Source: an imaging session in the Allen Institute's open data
# A motor cortex neuron that waited for the spout it was meant to move

One neuron in a mouse's motor cortex was given control of a water spout. When the cell brightened, the spout stepped towards the mouth. The mouse earned water on 76 of 104 trials, and most rewards coincided with a large burst in that cell. It looks like an animal that has learned to command a single neuron.

The order of events says something else. Noise in the cell's resting signal usually carried the spout most of the way. Once the spout was within reach, the mouse licked at it and the neuron burst, sometimes supplying the last few steps and sometimes too late to supply any. The cell behaved like part of a circuit for reaching towards the spout, and it did so from the first trial. After 16 minutes, as the mouse's drinking waned, the cell almost stopped bursting. The rewards kept coming at the same rate.

## The circuit and the task

Layer 2/3 of motor cortex is a recurrent network of excitatory pyramidal cells and inhibitory interneurons. It combines sensory and thalamic input and drives the deeper cells that project to the brainstem and spinal cord. A brain-computer interface gives this network an artificial output: the experimenter picks one "conditioned neuron" and makes reward depend on it. In the published study of this task, mice raised that neuron's activity within tens of trials, while most surrounding cells changed little (Daie and colleagues, 2026, bioRxiv preprint).

Here, 22 hand-picked cells were followed for 21 minutes, 125 µm deep in the primary motor cortex of a male mouse aged five and a half months. Its excitatory neurons carried the calcium indicator GCaMP6s. Activity is given as a percentage of each cell's resting fluorescence. A "burst" is an episode in which the conditioned neuron rose more than 70% above rest, presumably a volley of spikes.

Each trial began with the spout withdrawn and a sound cue. Fluorescence above a threshold advanced the spout in steps of 0.68 mm, faster the brighter the cell, after a delay of about 0.4 s. If it made nine steps within 10 s, the next lick released water. The spout then stayed at the mouth, and the next trial waited for the cell to dip below threshold. The mouse licked before the spout arrived even on the first trial, so it probably knew the apparatus, but its training history is not recorded. Tongue contacts and brain movement were measured; pupil, face and limbs were not available.

## Noise brought the spout within reach

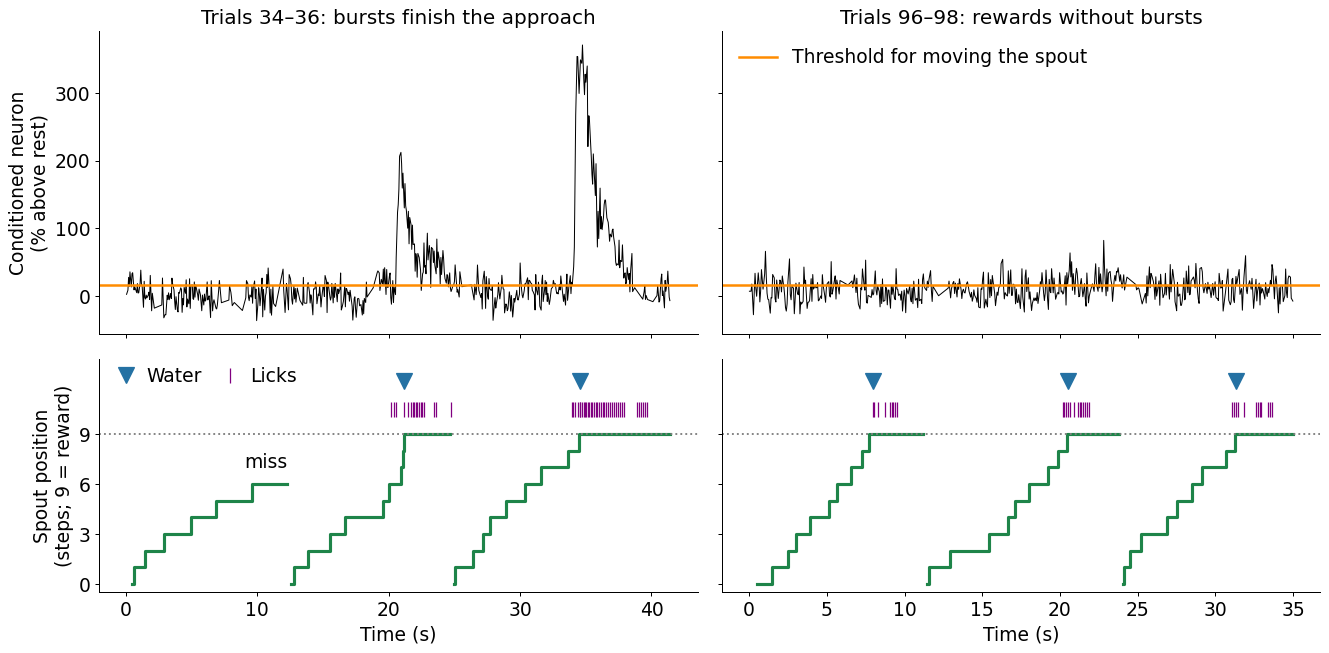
The figure shows three trials from the first half of the session and three from near its end. Between bursts, the conditioned neuron's signal flickered by about 15% from frame to frame. One frame said almost nothing about the next (correlation about 0.1). Calcium signals cannot behave that way, since this cell's bursts took about a second to fall by half. The flicker is most likely photon noise.

The threshold lay inside this flicker, so the spout crept forward at roughly 0.5 to 1.1 steps per second while the cell was quiet. Only 21% of the 847 steps made during trials came from bursts. Even on missed trials the spout typically travelled six of the nine steps.

The link between cell and spout was real. Applying the task's stepping rule to this cell's recorded signal reproduces the outcome of 103 of the 104 trials. Yet most rewards did not need a burst. The mouse won 45 of trials 18 to 80, or 71%, and in simulation about 32 of those wins survive when the bursts are replaced with resting noise. Removing the cell's smaller events too lowers success to roughly 30%, a figure sensitive to what counts as rest. Nor did the timing of its activity help: simulated trials started at random moments in the same stretch of recording succeed about 75% of the time.

## The neuron burst when the spout came near

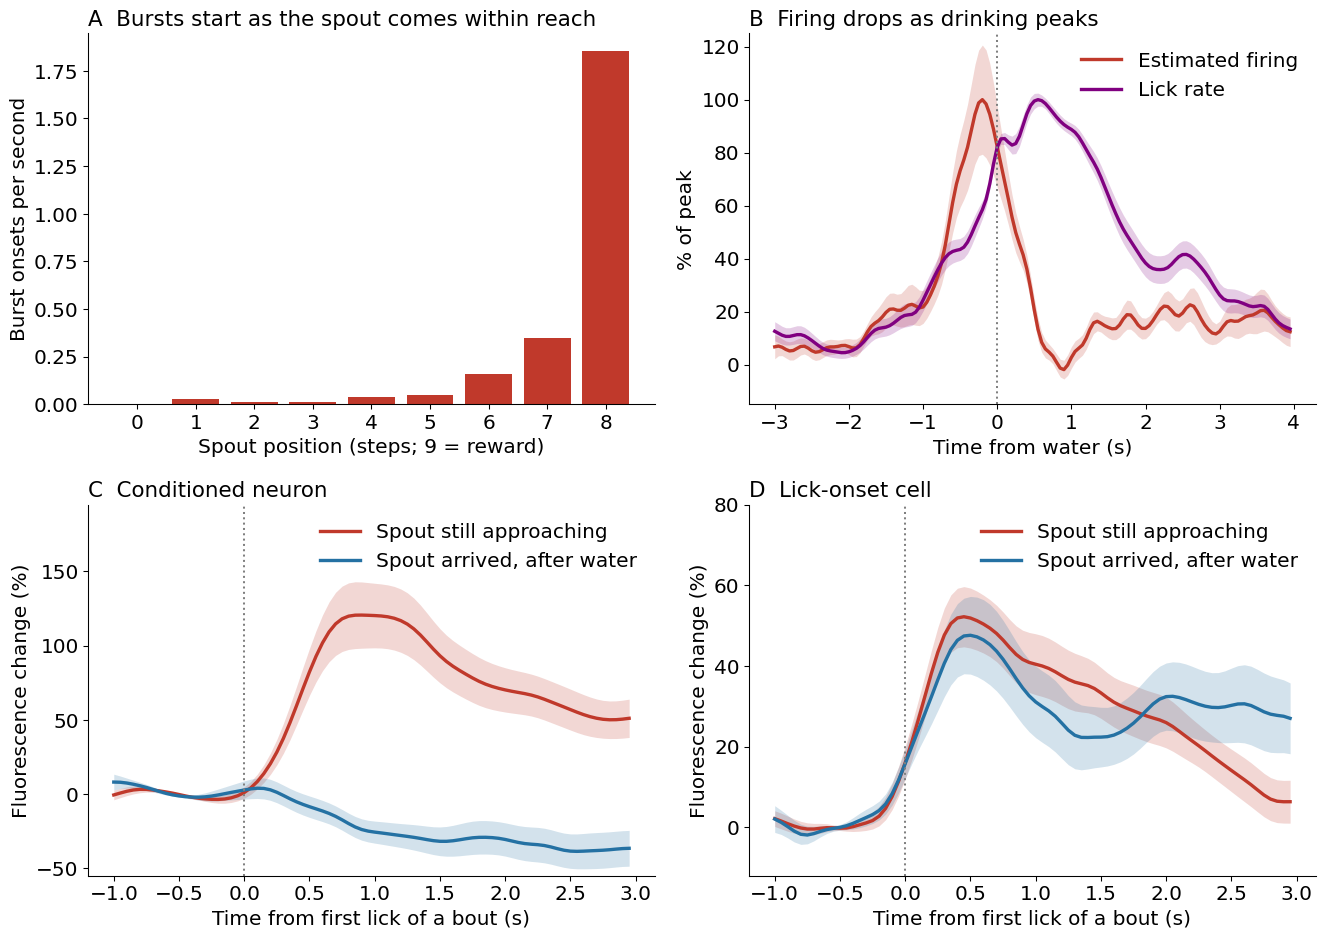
Because noise moved the spout at an irregular pace, its position can be separated from the time elapsed in the trial. The neuron followed position (panel A). Over the first 80 trials, bursts began at a rate of 1.4 per minute while the spout had made five steps or fewer, and at 26 per minute once it had made six to eight. That nineteen-fold rise took place over about 2 mm of travel.

Elapsed time added nothing detectable. With the spout far away, the rate was 1.4 per minute in both the first and second halves of the trial. The cell showed no average response to the start cue.

The tongue first touched the spout at step five at the earliest, and most often at step eight. Of 49 bursts that began during an approach, 39 began at step six or later, and in 35 of those the tongue had touched the spout within the preceding second. A near spout without licking drew only about two bursts per minute. The fluorescence rose about 0.3 s after licking began. The indicator is too slow to settle whether the first spikes preceded the first contact, but the cell gave no long advance warning.

Water typically followed 0.7 s after a burst began, which left little time to act through the 0.4 s delay. Roughly a third of the bursts that began with the spout near came too late to move it at all. The rest supplied one to three steps.

The probable mechanism is a loop that runs through the animal. The mouse senses the nearing spout and reaches for it. Reaching recruits the neuron, and the neuron, if it fires soon enough, pulls the spout in. Such a loop needs no new synaptic change in order to work. It was completed in only about 21 of the first 59 successes; in the others, bursts came earlier, too late or not at all.

Ten bursts did begin with the spout at step five or earlier. They could have been deliberate commands. However, most came with small shifts of the brain like those seen during licking, so they may have been licks that fell short.

## It fired for the reach and little for the drink

The conditioned neuron did not simply count licks. Its firing, estimated by allowing for the slow decay of the indicator, peaked just before water arrived (panel B). About a second after water, the lick rate had nearly doubled, from 4.0 to 7.6 per second, yet estimated firing had fallen by about 80% or more, back towards its level early in the approach. Volleys at other times were about as brief, lasting under a second, so water need not have switched the cell off.

The clearer distinction appeared at the start of licking bouts (panel C). In 55 bouts aimed at a spout that was still approaching, the cell brightened by 70% on average over the first second. In 39 bouts that resumed after a reward, with the spout already close, it did not brighten on average; its fluorescence went on decaying from earlier activity. Resumed bouts held fewer licks, but the contrast remained among brisk bouts. Two neighbours shared this preference more weakly.

Another neighbour, which I will call the lick-onset cell, made no such distinction (panel D). It rose by 43% and 38% in the two kinds of bout. Within one patch of cortex, then, one cell marked the start of licking in general, while another marked licking at a target that had not yet arrived.

Water was not needed for a burst: two began on failed trials with the spout stranded at step eight. Nor is movement of the tissue a likely source. Brain shifts of about 3 µm during licking came with an 85% rise in the cell, but equally large shifts away from any lick came with only 7%.

Other work has shown that tongue-jaw motor cortex encodes lick direction and is needed for licking to the opposite side (Mayrhofer and colleagues, 2019, Neuron). Daie and colleagues, however, targeted the forepaw region. Here, approach bouts shifted the brain by about 2 µm and resumed bouts hardly at all. My guess is that this cell takes part in the effort of reaching, whether by tongue, forelimb or posture. Expectation of water would fit much of the evidence too. Two observations also warn against a simple movement label. At least ten bursts began after water, with the spout close. And of 14 approach bouts that were not promptly rewarded, only one drove a large burst, so reaching did not guarantee firing.

## The bursts did not grow with practice

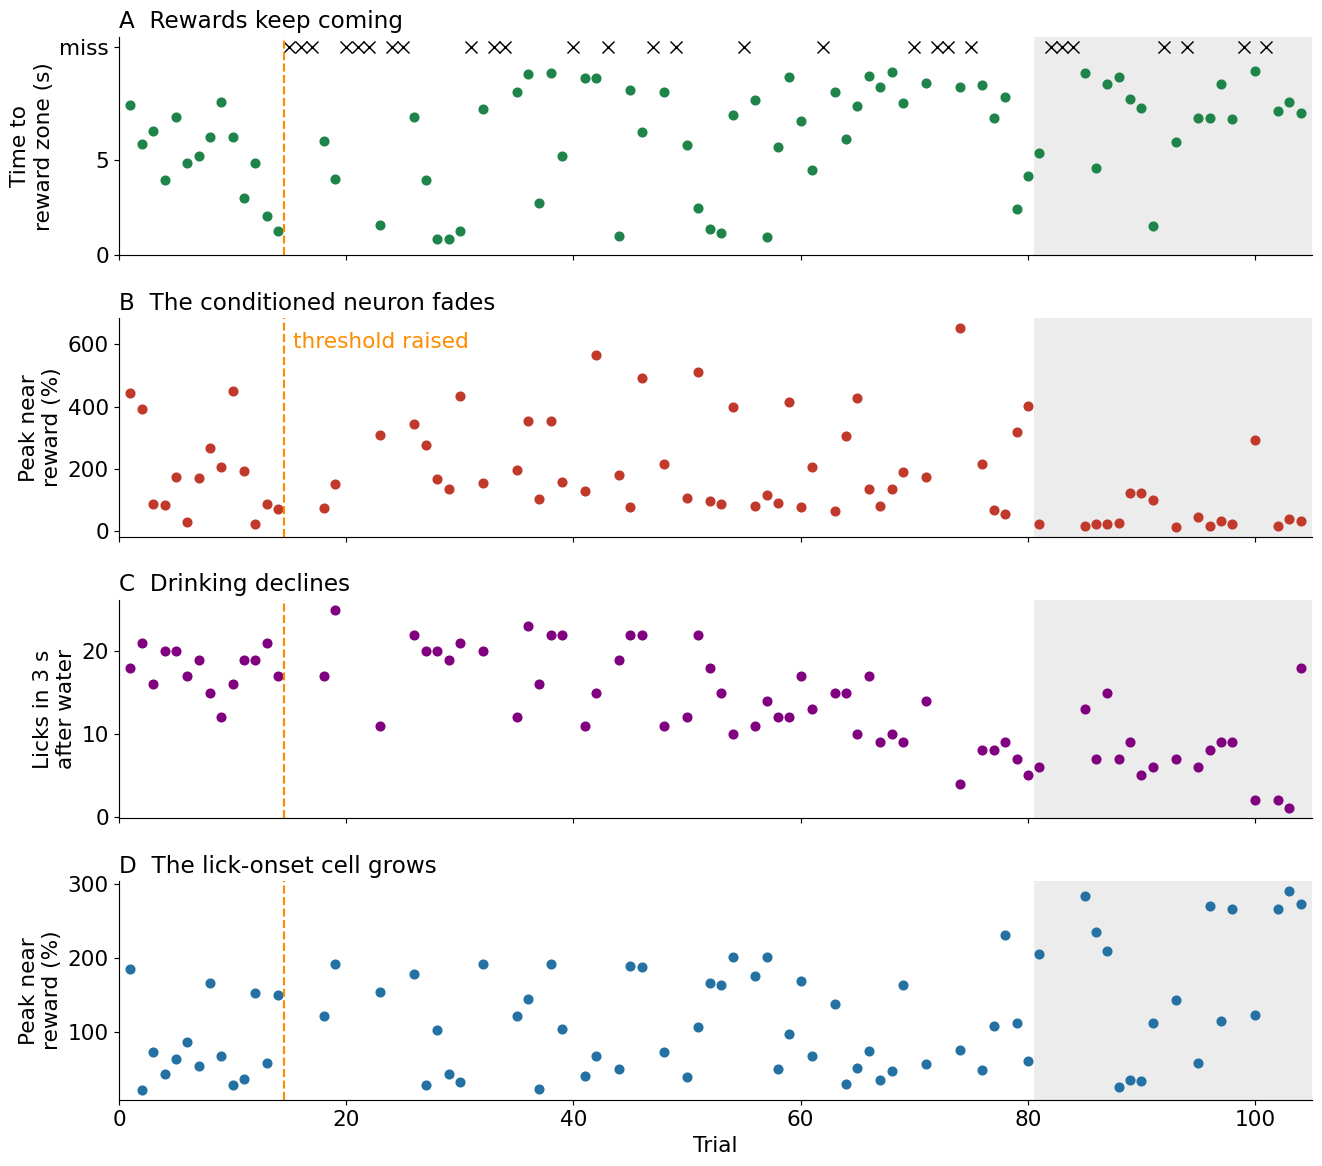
The task engaged the neuron strongly. Large calcium events occurred about 0.5 times per minute in six minutes of rest beforehand, and 3.3 times per minute during the first 80 trials. But the response was there at once, reaching about 450% on the first trial. Its median peak around reward was 173% in trials 1 to 40 and 176% in trials 41 to 80 (panel B).

The rules changed early on. For the first 14 trials the threshold lay below the cell's average resting signal, and every trial succeeded, as noise alone would nearly ensure. The threshold was then raised by a quarter. On the next three trials the spout stalled after five, three and two steps. The tongue never touched it on its way in, and the neuron never burst, though three trials are a weak test of deliberate control. The threshold was partly lowered at trial 18 and stayed there.

Success afterwards rose from 61% in trials 18 to 40 to 78% in trials 41 to 80. That could hint at learning, but it is within chance (p = 0.25), the resting signal was drifting upwards, and successful approaches tended to become slower. Bursts with the spout far away, the ones a skilled animal would need, numbered seven in the first 40 trials and three in the next 40.

Fourteen trials were won in under 3 s. In ten of them the cell was already active when the cue sounded, compared with one of the 62 slower successes. The fastest trials thus mostly inherited activity from the interval before them.

One possible reason for the lack of improvement is that there was little to teach it. Most spout movements carried little information about the cell's spiking, and water already came on most trials.

## The neuron faded, and the rewards continued

Around trial 81 the cell changed abruptly (grey region). Its median peak around reward fell from 174% to 28%. Bursts had accompanied 53 of the first 59 successful approaches, but only 4 of the last 17. The mouse nevertheless succeeded on 71% of the last 24 trials and collected 3.6 rewards per minute, the same rate as before.

A small drift can account for this. The cell's resting fluorescence had crept up by 4%, which lifted the share of resting frames above threshold from 19% to 27%. In simulation, noise at this new level wins about 86% of trials unaided, somewhat more than the mouse actually won. With the flicker smoothed away, only three of the late trials would have succeeded. A quiet cell also let the next trial start sooner, a median 3.7 s after water instead of 5.9 s.

The cell was still in view, producing a 290% burst on trial 100. The mouse, however, had changed. Licks in the 3 s after water fell from a median of 19 in the first 40 trials to 7 in the last 24 (panel C). Licking ahead of the spout's arrival occurred on 85% of successes up to trial 80 and on 47% afterwards. Satiety is the natural explanation, although fatigue or falling arousal would look similar.

Less frequent reaching is not the whole account. Drinking declined gradually, whereas the neuron dropped suddenly. Even when the mouse did lick early, the cell's median peak was 73% in late trials against 183% before. Either those reaches were weaker, or the cell's input depends on motivation as well as movement.

The cortex did not fall quiet as a whole. The lick-onset cell's median peak around reward grew from 87% to 205% (panel D). In late trials it reached 265% when the mouse waited for the spout and 86% when the mouse licked early. The two cells tended to take turns across those 17 rewards (rank correlation −0.52). This is a small sample, but it suggests that the same water was now being collected by a different action, with different cells.

## Drinking split the neighbours

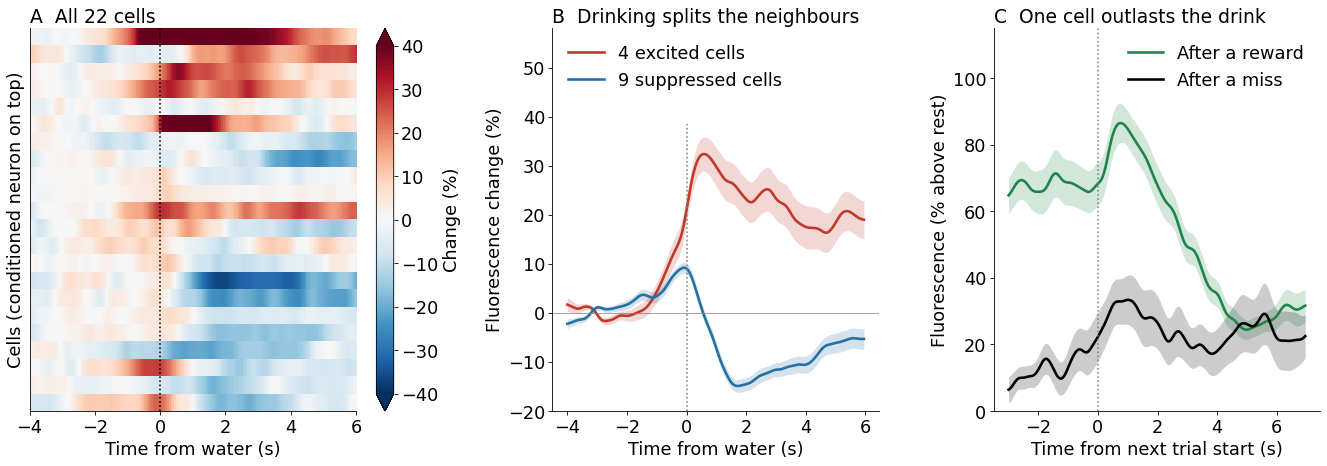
The other 21 cells were only weakly correlated; the median correlation between pairs in the field was 0.09. They divided most clearly when water arrived. From 1 to 3 s after reward, nine were dimmer than they had been a few seconds before it, by 13% on average, and four were brighter, by 25% (panels A and B; each beyond chance at p < 0.01). The pattern across cells repeated in alternate trials (correlation 0.85). Suppression was deepest 1.7 s after water and had only partly recovered by 6 s.

Some of this probably belongs to the surrounding tissue. The signals include light from neighbouring axons and dendrites, and even nearly silent cells brightened slightly before reward and dimmed after it. Six of the nine suppressed cells remained so after allowing for brain movement, and four after allowing for this shared background. All four excited cells passed both checks, so suppressed cells need not truly outnumber excited ones. The widespread brightening just before reward was much more fragile: it appeared in 11 neighbours, but only two or three survived either check.

The conditioned neuron's burst was therefore not part of a demonstrable surge in all the cells. A plausible mechanism for the dimming is that input related to waiting and aiming is withdrawn once the tongue finds water. Local inhibition, recruited by the cells that drinking excites, could contribute, but interneurons were not recorded.

## One cell came on as the licking stopped

One of the excited cells was most active after the first bout of drinking, and often still active when the next trial began. Just before the next cue, a median 5.5 s after the reward, it stood 68% above rest, compared with 15% after a miss (panel C). It was still at 64% in the 17 cases with no recorded lick for 3 s. It rose a little further at the cue and then subsided over about 4 s. The plateau in the figure is an average of irregular swells: the cell stayed above 30% from 2 s after water until the cue on only about 40% of rewarded trials.

As the mouse drank less, this cell came on sooner. In the first 50 trials, the first drinking bout ended a median 2.7 s after water and the cell rose at about 3 s; in the last 24, both happened at about 1 s. Its peak also grew, from about 125% to 175%. Its level 1 to 3 s after water thus rose from 34% to 101%. It may follow swallowing or other mouth movements that come after licking, or it may hold a brief trace of the outcome.

Across the 21 neighbours, activity just before the cue identified the previous outcome on held-out trials with a score of 0.96, where 0.5 is chance and 1 is perfect. This need not be memory, since a reward also left the spout at the mouth and the mouse fresh from licking. The same activity did not predict the coming outcome (0.55), as expected if noise set most of the spout's pace. Six cells brightened at the start of a trial, when the spout withdrew and the cue sounded, and one dimmed. No cell responded reliably to the unsignalled moment at which a trial timed out.

## What this session shows

These are observations from one mouse and 22 selected cells, and they do not contradict the learning reported across many sessions of this task. They show that a patch of superficial motor cortex can divide the simple act of getting a drink among different cells: for starting to lick, for licking at an approaching target, and for the aftermath of water. The balance among those cells shifted within minutes as the animal's drinking declined.

The interface happened to be attached to a cell that fired mainly over the spout's last two millimetres. The success rate was 71% both when that cell was bursting on most trials and when it had nearly stopped, so performance alone revealed little about what the cortex was doing.

